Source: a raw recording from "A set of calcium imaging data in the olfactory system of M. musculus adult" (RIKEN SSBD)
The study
Two-photon GCaMP calcium imaging in living adult mice, from sensory neuron cell bodies in the epithelium, to their axon terminals in olfactory bulb glomeruli, to mitral/tufted cells. The collection was made to compare activity during nasal airflow with activity during odors at several dilutions.

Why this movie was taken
It is one trial of a series on olfactory sensory neuron (OSN) cell bodies in the olfactory epithelium of an anesthetized mouse; the other listed trials are airflow, valeraldehyde and benzaldehyde. The odor here is amyl acetate 1:1000, inferred from the label 'Aa1000'. The indicator is GCaMP3 (brighter when calcium rises). Both panels show the same 378 x 119 µm field, 0.99 µm per displayed pixel. Top: fluorescence in gray, fixed contrast, lightly smoothed. Bottom: dF/F against the mean of 4-9 s, 3 µm blur: black no change, red +18%, yellow +48%, white +90% or more, blue -15%, cyan -30%. There are 332 frames 0.105 s apart, 0.0 to 34.8 s. Stimulus times are not recorded; onset near 11 s is only inferred from sampled trials, and the end is unknown. No motion or bleaching correction was made, and detector offset was not subtracted. No breathing trace is included.

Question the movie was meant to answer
Does calcium change in any OSN cell bodies during the trial, and if so, where, when, in which direction and for how long?

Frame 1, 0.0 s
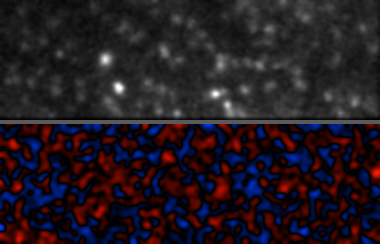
The olfactory sensory neurons are at rest, before the inferred odor onset, with their cell bodies scattered through the epithelium of a living, anesthetized mouse. Each mature neuron normally sends a dendrite to the mucosal surface, where its cilia carry essentially one type of odorant receptor, and an axon to the olfactory bulb. From other work, odorant binding acts through Golf and adenylyl cyclase III to raise cAMP, opening cyclic-nucleotide-gated channels. Calcium entry then opens chloride channels that deepen the depolarization, and spiking opens voltage-gated calcium channels. GCaMP3 in the soma reports the resulting calcium rise, more slowly than the spikes themselves.

Amyl acetate should therefore recruit only neurons whose receptors bind it, probably a dispersed subset. Many OSNs also respond to airflow pressure, so a response here would need comparison with the airflow trial.

Most somata are dim, and a few stand out strongly; these may hold more resting calcium, express more GCaMP3, lie better in focus or be unhealthy, and brightness alone cannot tell. The dF/F map shows small rises and falls mixed across the field without following the cell bodies, as single-frame noise would, so no neuron is convincingly active yet.

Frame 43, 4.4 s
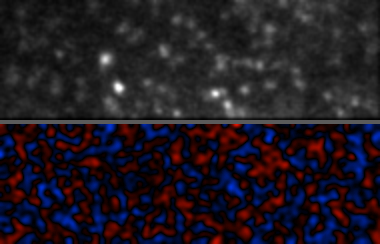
The sensory neurons stay at rest through these first 4.4 s, with no soma showing a calcium rise or fall that persists. The dF/F patches change place from one sampled moment to the next and do not settle on cell bodies, so they still look like noise. The few strongly fluorescent neurons hold nearly the same brightness and position. Their signal is therefore a steady property of those cells, such as GCaMP3 level, resting calcium or focus, rather than a passing burst of activity.

This does not mean the neurons are silent. In other work, OSNs fire spontaneously at low, irregular rates, partly driven by basal receptor activity, and isolated spikes probably add too little somatic calcium for GCaMP3 to reveal in single frames. Any breathing-linked airflow response is likewise too small to see here, or missed between sampled moments. The quiet, stable field gives a usable baseline for judging a later odor response.

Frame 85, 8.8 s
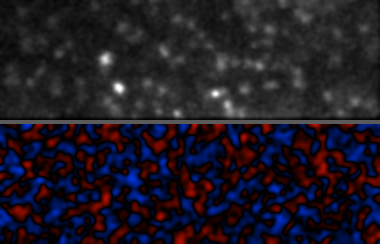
The sensory neurons remain at rest up to 8.8 s, and no soma rises or falls in a way that outlasts the flicker between sampled moments. The brightest cells keep their fluorescence and position, while the fainter ones waver only slightly, with no shared direction.

This interval falls almost entirely within the 4-9 s reference window, so dF/F must average close to zero here. The map could still reveal a brief, strong calcium transient or a steady drift, and it shows neither. Resting calcium is probably held down by pumps and Na+/Ca2+ exchange that balance the small entry from sparse spontaneous firing.

If breathing drives these neurons, its effect on somatic calcium is too small or too fast to pick out. The stable positions also matter: tissue movement is unlikely to mimic a response so far, and a later rise confined to particular somata would stand out as activity.

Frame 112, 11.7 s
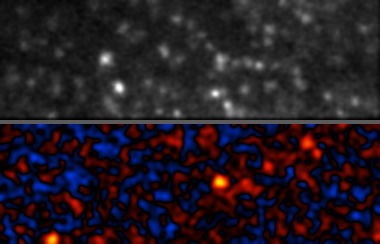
A few sensory neurons have begun to raise their calcium, the first change in this trial that follows cell bodies, and they do not start together. At 11.1 s the field was still near baseline. The lower-edge neuron leaves the noise at about 11.3 s and climbs steadily, with a soma in the upper right following more slowly. The mid-field neuron stays flat until 11.4 s, then jumps, so that by 11.7 s it and the lower-edge neuron have both risen by roughly half. The upper-right soma has gained about a fifth; smaller rises beside the mid-field neuron need to persist to be convincing.

The timing fits the inferred odor onset, and the sparse pattern suits amyl acetate binding only certain receptors. The cAMP-gated current has probably depolarized these neurons, with spiking then admitting calcium at the soma. Staggered starts could reflect odor reaching each knob at a different moment, or receptor affinity and spike threshold. Airflow is a poor alternative: in the airflow trial of this same field these somata gain at most about a quarter, slowly, amid a diffuse rise.

The brightest neurons barely change, so resting brightness does not predict responsiveness. The tissue moves by only about 0.1 µm, too little to mimic these rises, even at the edge.

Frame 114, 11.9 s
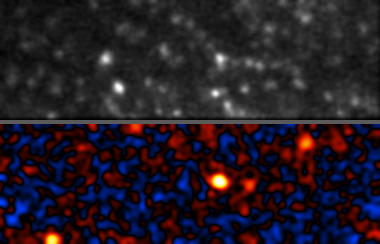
The responding sensory neurons are still gaining calcium, so entry is outpacing clearance in their somata. Over these 0.2 s the mid-field neuron climbs at each step, from roughly half above baseline to near 90%, while the lower-edge neuron, which started earlier, rises more slowly to about two-thirds. Steady growth at fixed positions makes both hard to explain as noise. The upper-right soma also climbs at each step, from about a fifth to over a third, so it is a real responder. A cell beside the mid-field neuron wavers around a fifth to a quarter. Other faint patches come and go.

The climb probably reflects continued spiking, with voltage-gated calcium entry summing in the soma; GCaMP3's binding lag would add some delay. The mid-field neuron's late but steep rise suggests abrupt recruitment into strong spiking, whereas the others build more gradually. Differing slopes could reflect receptor affinity for amyl acetate, but also odor arrival, indicator level, focus or baseline brightness. The brightest resting neurons remain unchanged, which argues against a general brightening.

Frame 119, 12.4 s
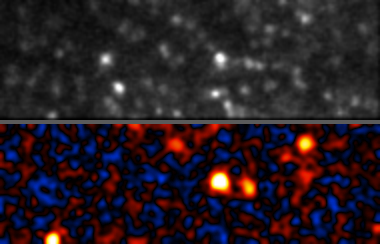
The recruited sensory neurons keep accumulating calcium, and the weaker responders now clearly join the climb. By 12.4 s the mid-field and lower-edge neurons have both reached 90% above baseline, where the map can no longer show their peaks. The upper-right soma has grown from about a third to nearly two-thirds, and the cell beside the mid-field neuron from about a quarter to over 40%, with some wavering. A soma in the upper middle has been raised by roughly a quarter since about 12.2 s, and one at the upper edge by a similar amount; both are probable late or weak responders.

Entry therefore still exceeds clearance more than a second after the first cell began to respond, probably through continued spiking, since GCaMP3 binds calcium within a fraction of a second. The staggered growth could reflect lower receptor affinity, slower odor arrival through mucus, or simply later detection of small signals. A gap separates the mid-field neuron from its neighbor, arguing against light spillover alone. The neighbor is also a separate neuron with its own tuning: in the valeraldehyde trial of this field it rises by about 80%, while the mid-field neuron gains only about a fifth.

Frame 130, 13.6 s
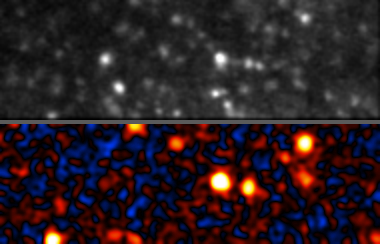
The odor response has moved from fast recruitment to slower growth, with calcium held high in the strongest neurons and still climbing in weaker ones. The mid-field neuron stays at the 90% limit, so its plateau and a slow rise cannot be told apart; the lower-edge neuron is also clipped in the map, but its fluorescence keeps rising, by about a third. The upper-right soma climbs from about two-thirds to 90%, mostly by 13.1 s, and the mid-field neuron's neighbor from over 40% to about 70%. A cell at the upper edge has stayed clearly raised since 12.5 s and reaches about half. A cell below the upper-right soma is firmer at 13.4-13.6 s, at about a third, and a small spot between the two follows it at about a quarter.

Growth lasting almost two seconds is too slow for GCaMP3's lag alone, so calcium is probably still entering through sustained spiking. Slower climbers may bind amyl acetate more weakly or receive it later. The upper-middle soma dips to around a fifth near 12.8-13.1 s before recovering, so its spiking may be weak or intermittent, or the dip may be noise. The brightest resting neurons change by no more than about a tenth, keeping the response selective.

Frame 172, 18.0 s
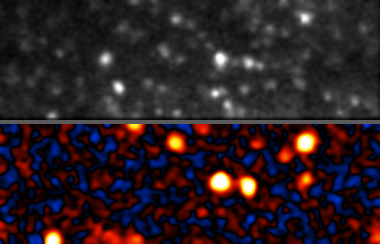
The odor response is now sustained: calcium stays high in the recruited neurons for more than six seconds after the first rise, while slower responders keep gaining. The mid-field and upper-right somata hold at the 90% limit. The mid-field neuron's neighbor passes from about 70% to near the limit by 15 s and still grows slowly, and the upper-middle soma climbs from about a quarter to nearly two-thirds. Weaker responders are settled too: the upper-edge cell holds at about half, the cell below the upper-right soma and a small spot between them at about a third, and somata along the lower edge and at the right border by a quarter to a third.

GCaMP3 releases calcium within a fraction of a second in vitro at 37 °C [PMC4630588], so entry likely continues, probably because amyl acetate is still present. The lower-edge neuron peaks near 15.5 s and then eases by about a tenth while others still rise. In other work, calcium-calmodulin desensitizes the cAMP-gated channels, so this may be mild adaptation, but odor supply could also differ locally.

The lower bright left-hand neuron remains unchanged, while the upper one has risen by about a tenth, a weak response easily missed against its strong resting signal.

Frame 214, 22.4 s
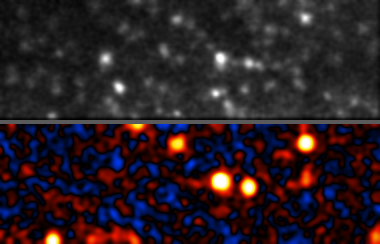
The recruited sensory neurons pass from a sustained plateau into decay about ten seconds after the first rise. Slower responders keep gaining almost to the end of the plateau: the upper-middle soma reaches about three-quarters above baseline near 20.5-21 s, and the mid-field neuron's neighbor peaks near 20 s. Then, at about 21.5 s, most responders turn down together. By 22.4 s the lower-edge, upper-right and upper-middle neurons have lost about a fifth of their signal, the neighbor somewhat less, and the upper-edge cell about a quarter. The mid-field neuron stays clipped in the map, but its fluorescence has just begun to dim.

So nearly simultaneous a turn in cells that rose at different speeds points to a shared cause, most simply amyl acetate delivery ending after about 10 s, though no stimulus record confirms it. Desensitization would more naturally differ between cells, and may explain the earlier, gentler easing of the lower-edge neuron. Background fluorescence is level, so bleaching is not responsible.

The cluster along the lower edge rose to about a third and falls with the rest. Tissue shift stays near 0.1-0.2 µm, so these are weak responders. The upper bright left-hand neuron is still raised by about a tenth; the lower one is unresponsive.

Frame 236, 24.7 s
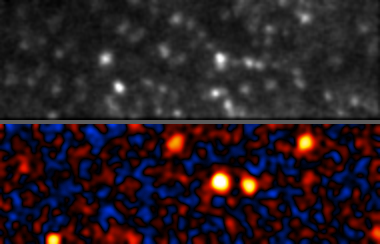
Calcium is now falling in all the recruited sensory neurons, so clearance has overtaken entry and the response is in its decay phase. From 22.4 to 24.7 s the upper-right, lower-edge and upper-middle somata each lose about a third of their signal at a steady pace, and the mid-field neuron's neighbor about a quarter. On the map the first two and the neighbor end near 70-75% above baseline, and the upper-middle soma a little over a third. The upper-edge cell loses about half, the cell below the upper-right soma a third, and the small spot beside it is already close to baseline. The mid-field neuron still exceeds the map's limit, but its fluorescence has dimmed by several percent, so it declines too, only more slowly.

The shared timing suggests that amyl acetate is leaving the mucus, though desensitization of the transduction channels could contribute. A decline with a time constant of about five seconds in the faster cells is too slow for an abrupt stop in entry followed by GCaMP3 decay alone, which takes a fraction of a second in vitro [PMC4630588]; spiking more likely tapers, or the soma clears calcium slowly. The upper bright left-hand neuron loses most of its small rise in step, while the lower one holds steady, so bleaching is not the cause. The lower-edge cluster weakens too, as expected of weak responders.

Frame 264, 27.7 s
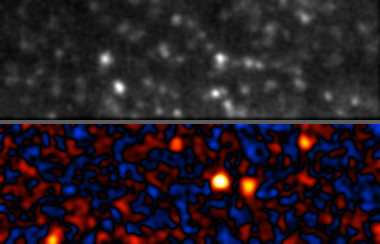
Calcium keeps falling in the recruited sensory neurons along the same exponential course as just before, losing a nearly constant fraction each second. From 24.7 to 27.7 s the upper-right soma slides from about three-quarters above baseline to just over 40%, the lower-edge neuron from about 70% to 40%, and the mid-field neuron's neighbor from about three-quarters to half. The upper-middle soma drops from over a third to about a quarter, and the upper-edge cell comes close to baseline. The mid-field neuron loses only about an eighth of its fluorescence, continuing a slow decline, and its map signal still reaches the 90% limit.

Time constants run from about five or six seconds in the upper-right and lower-edge neurons to eight in the neighbor and over twenty in the mid-field neuron. All far outlast GCaMP3's own decay, so they probably reflect residual odor in the mucus sustaining spiking, or slow calcium extrusion by pumps and Na+/Ca2+ exchange. The strongest responder staying high longest would fit a higher receptor affinity, but saturation of the indicator or a larger calcium load could do the same. The lower bright left-hand neuron and the background hold steady, so bleaching is an unlikely cause. No new neuron responds convincingly.

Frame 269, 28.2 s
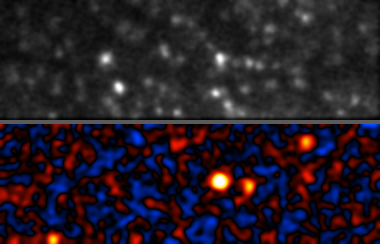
The recruited sensory neurons stay in the slow tail of the response, with little net calcium change over this half second. The mid-field neuron still reaches the 90% limit, and its decline is too slow to follow at this scale. Its neighbor hovers near half above baseline and ends slightly lower, the upper-right soma settles at just under 40%, and the upper-middle soma stays raised by about a fifth to a quarter. These changes barely exceed frame-to-frame flicker. The lower-edge neuron dips around 28.0-28.1 s and is back by 28.2 s, so that dip is not an event.

Calcium entry therefore nearly keeps pace with clearance, or extrusion is simply slow; half a second cannot tell residual odor-driven spiking from sluggish removal. The bright left-hand neurons are steady, and the patches around and below them shift without following cell bodies, so no late responder or suppressed neuron emerges there.

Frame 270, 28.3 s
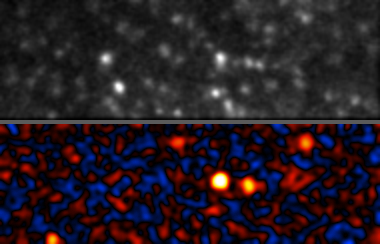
The recruited sensory neurons show no resolvable calcium change over this single 0.1 s step; they remain in the slow tail of the response. The mid-field neuron still exceeds the 90% limit, while its neighbor and the lower-edge neuron stay somewhat below half above baseline. The upper-right soma reads slightly lower and the upper-middle soma slightly higher, at about a fifth, but opposite shifts of this size match the flicker between frames. Both remain raised.

GCaMP3 itself could follow a change within a few such steps, since its calcium release has a half-time of roughly 0.13 s at 37 °C in vitro [PMC4630588]. The somatic signal, by contrast, is falling over several seconds, so only a percent or two should be lost in 0.1 s. This step therefore cannot separate residual odor-driven spiking from slow extrusion. The cell below the upper-right soma keeps a small residual rise, about a tenth, within a diffuse patch that is not renewed activity. The two bright left-hand neurons show no change.

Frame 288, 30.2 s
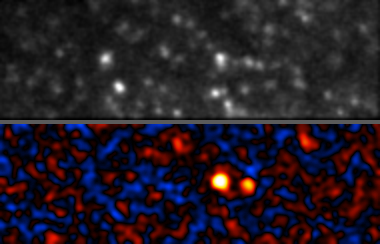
The sensory neurons are leaving the response at different rates, with calcium falling faster in some while the mid-field neuron stays high. From 28.3 to 30.2 s the lower-edge and upper-right neurons both slide from just under 40% above baseline to about a quarter, continuing their earlier decline; single low readings near the end are flicker around that slope rather than a sudden drop. The mid-field neuron still exceeds the map's limit although its fluorescence keeps dimming slowly. Its neighbor loses little, from just under half to just over 40%, and the upper-middle soma stays weakly raised at about a fifth.

The lower-edge neuron was the first to respond and among the strongest, yet since about 24 s it has been falling away faster than the slower-rising neighbor, and it now retains about a sixth of its own peak against over a third for the neighbor. Affinity alone is therefore unlikely to set duration; local odor clearance, desensitization or calcium extrusion probably differs between cells. Tissue shift of about a quarter of a micrometer is too small to produce a loss of this size. The cell below the upper-right soma has nearly returned to baseline, and no new responder appears.

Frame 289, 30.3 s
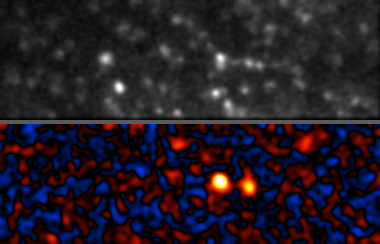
The recruited sensory neurons show no resolvable calcium change over this 0.1 s step, and they remain in the slow, uneven tail of the response. The mid-field neuron still exceeds the 90% limit, its neighbor flickers upward but averages a little over 40% above baseline, and the upper-middle soma holds at roughly a fifth. The upper-right and lower-edge neurons also stay near a fifth, at the low end of the flicker around their gradual decline, so one step adds nothing about the pace of their clearance.

The faint resting signal that runs from the mid-field neuron past its neighbor looks like a row of separate small spots, and the one just beyond the neighbor has not joined the response. The neighbor itself behaves as a separate neuron: it rose later and declined earlier here, and in the valeraldehyde trial of this field it responds strongly while the mid-field neuron gains only about a fifth. Patches among the somata left of the mid-field neuron rearrange without persisting, so no new responder appears there.

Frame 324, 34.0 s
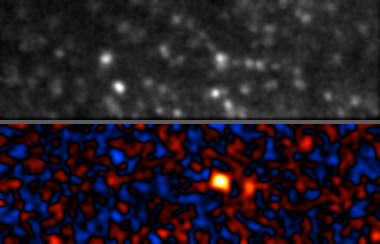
Calcium is still draining slowly from the recruited sensory neurons, and the strongest responder remains far from baseline more than 22 s after its first rise. The mid-field neuron still reaches the map's 90% limit, but its fluorescence signal falls by about a sixth over this interval, continuing the steady decline it has followed since about 22 s. Its neighbor falls unevenly from just over 40% to about 30%. The upper-right soma, despite a brief rise near 30.9 s, ends a little under a fifth, and the lower-edge neuron drops from about a quarter to 15%. The upper-middle soma keeps only about a tenth, small in any one frame but steady on average. The upper-edge cell and the small spot below the upper-right soma are back at baseline.

The weaker responders thus recover fully or nearly so, while the most strongly loaded soma empties most slowly. The long tail probably reflects lingering odor sustaining weak spiking, slow extrusion, or both. The lower bright left-hand neuron and the background stay steady, making general bleaching an unlikely cause, and no late responder persists.

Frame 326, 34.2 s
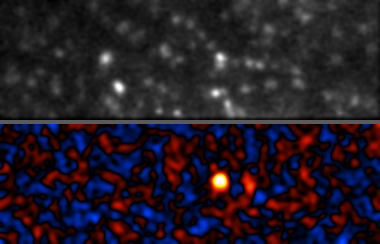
The recruited sensory neurons show no resolvable calcium change over these 0.2 s, and the slow, uneven tail of the response continues. The mid-field neuron still nears the 90% limit, and small changes in the size of its clipped core are flicker around its slow decline. Its neighbor stays near 30% and ends marginally weaker, while the upper-right soma wavers a little below a fifth. Along the lower edge no compact rise holds in every frame, but the lower-edge neuron still averages about 15% above baseline, so it has not fully recovered.

An upper-middle patch sharpens over a faint soma at 34.1 s, then spreads into a diffuse streak; that soma keeps a residual rise of about a tenth, so this is not a renewed response. The bright left-hand neurons remain steady. So short a step cannot distinguish lingering odor-driven entry from slow extrusion, but the strongest responder has clearly not recovered as the trial nears its end.

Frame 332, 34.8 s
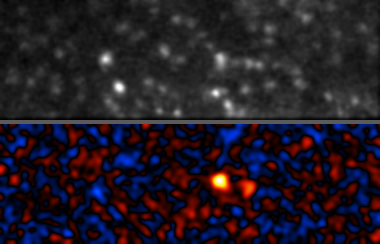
The trial ends with the strongest responder still heavily loaded with calcium, about 23 s after its first rise. The mid-field neuron's clipped core is smaller in the last sample, and its soma looks dimmer than at 34.2 s; one final sample cannot show a faster decline, but its signal is now no more than about 60% of its plateau. Its neighbor rises to nearly 40% around 34.3 s, then returns to about 30%, so it stays raised with no net change. The upper-right soma wavers near 15%.

A weak rise flickers along one side of the lower bright left-hand neuron, paired with a fall on the opposite side. That pairing is what a slight tissue shift of a steady bright cell produces, so it is not calcium entry or suppression.

Across the trial, a sparse set of neurons gained calcium after about 11 s, turned down together near 21.5 s and recovered at different rates, and no soma showed a lasting fall. This fits selective amyl acetate activation for about ten seconds, followed by lingering odor or slow extrusion. A mechanical cause is unlikely: in the airflow trial of this field the same strong responders gain at most about a quarter, more slowly and amid a diffuse rise.

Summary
Olfactory sensory neurons turn odor binding into a cAMP-gated current, spikes and calcium entry, which GCaMP3 reports at the soma. From 0 to about 11.1 s no soma changed lastingly. The lower-edge neuron left baseline first, near 11.3 s, with the upper-right soma close behind; the mid-field neuron began at about 11.5 s but rose fastest. The mid-field and lower-edge neurons reached the 90% display limit by 12.4 s, the upper-right soma by about 13.1 s and the mid-field neuron's neighbor by about 15 s, while the upper-middle soma climbed slowly to about three-quarters above baseline near 21 s.

Most responders then turned down together at about 21.5 s, which suggests that odor delivery ended after about ten seconds. Recovery was smooth and roughly exponential, with time constants near 5-6 s in the upper-right and lower-edge neurons, 8 s in the neighbor and over 20 s in the mid-field neuron, which was still strongly raised at 34.8 s. Sustained spiking probably held the plateau; lingering odor or slow calcium extrusion could explain the tail, which far outlasts GCaMP3's own decay.

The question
Yes: calcium rises in a sparse set of somata. Five respond strongly: mid-field, its neighbor, lower-edge, upper-right and upper-middle. At least five more respond weakly but in step: the upper-edge cell (about half above baseline), the cell below the upper-right soma, a small spot between those two, a cluster along the lower edge and a cell at the right border (each roughly a quarter to a third). The upper of the two bright left-hand neurons rises by about a tenth. Rises begin between about 11.2 and 12.5 s; the spot and the upper-edge cell are back near baseline by about 25 and 28 s, while the five strong responders stay raised to the movie's end. No soma shows a lasting fall, although small decreases in dim cells would be lost in noise.

The movie answers where, when and in which direction clearly, but peak amplitude only partly, because the map clips and the mid-field and upper-right somata also saturate the gray image. Compare 0.0, 11.9, 20.8, 24.7 and 34.8 s. Amyl acetate as the cause is well supported: in the airflow trial of the same field the five strong responders gain at most about a quarter, slowly and amid a diffuse rise. Its airflow pulses may not match odor delivery, so a small mechanical part remains possible.

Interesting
1. Onset order does not predict duration. The lower-edge neuron rose first yet lost half its peak by about 24 s, against 26.5 s for the slower-rising neighbor, while the mid-field neuron had not lost half by the end. Receptor affinity, local odor clearance, adaptation or calcium extrusion may differ between cells. I am confident of the difference in decay, not of its cause. Repeated trials across dilutions with unclipped traces and timed odor pulses would test this.

2. The two brightest left-hand neurons were poor responders: the upper one rose by only about a tenth and the lower one not at all. In the airflow trial the upper one rises by about 40%, one of the clearest responses there, so it is alive and its GCaMP3 has room to brighten. It may be more airflow-sensitive than tuned to amyl acetate, though a focus change in that trial cannot be excluded. A flow series with and without odor, and forskolin to raise cAMP directly, would separate the two.

3. The strong responders carry different receptors, probably. In the valeraldehyde trial of this field the mid-field neuron's neighbor rises by about 80% while the mid-field neuron gains about a fifth; in the benzaldehyde trial the upper-middle soma passes the display limit while the mid-field, neighbor, upper-right and lower-edge neurons barely change. So the neighbor is a separate cell and not a process of the mid-field neuron. I am fairly confident, since each odor has one trial. Repeats, then single-cell receptor sequencing, would test it.

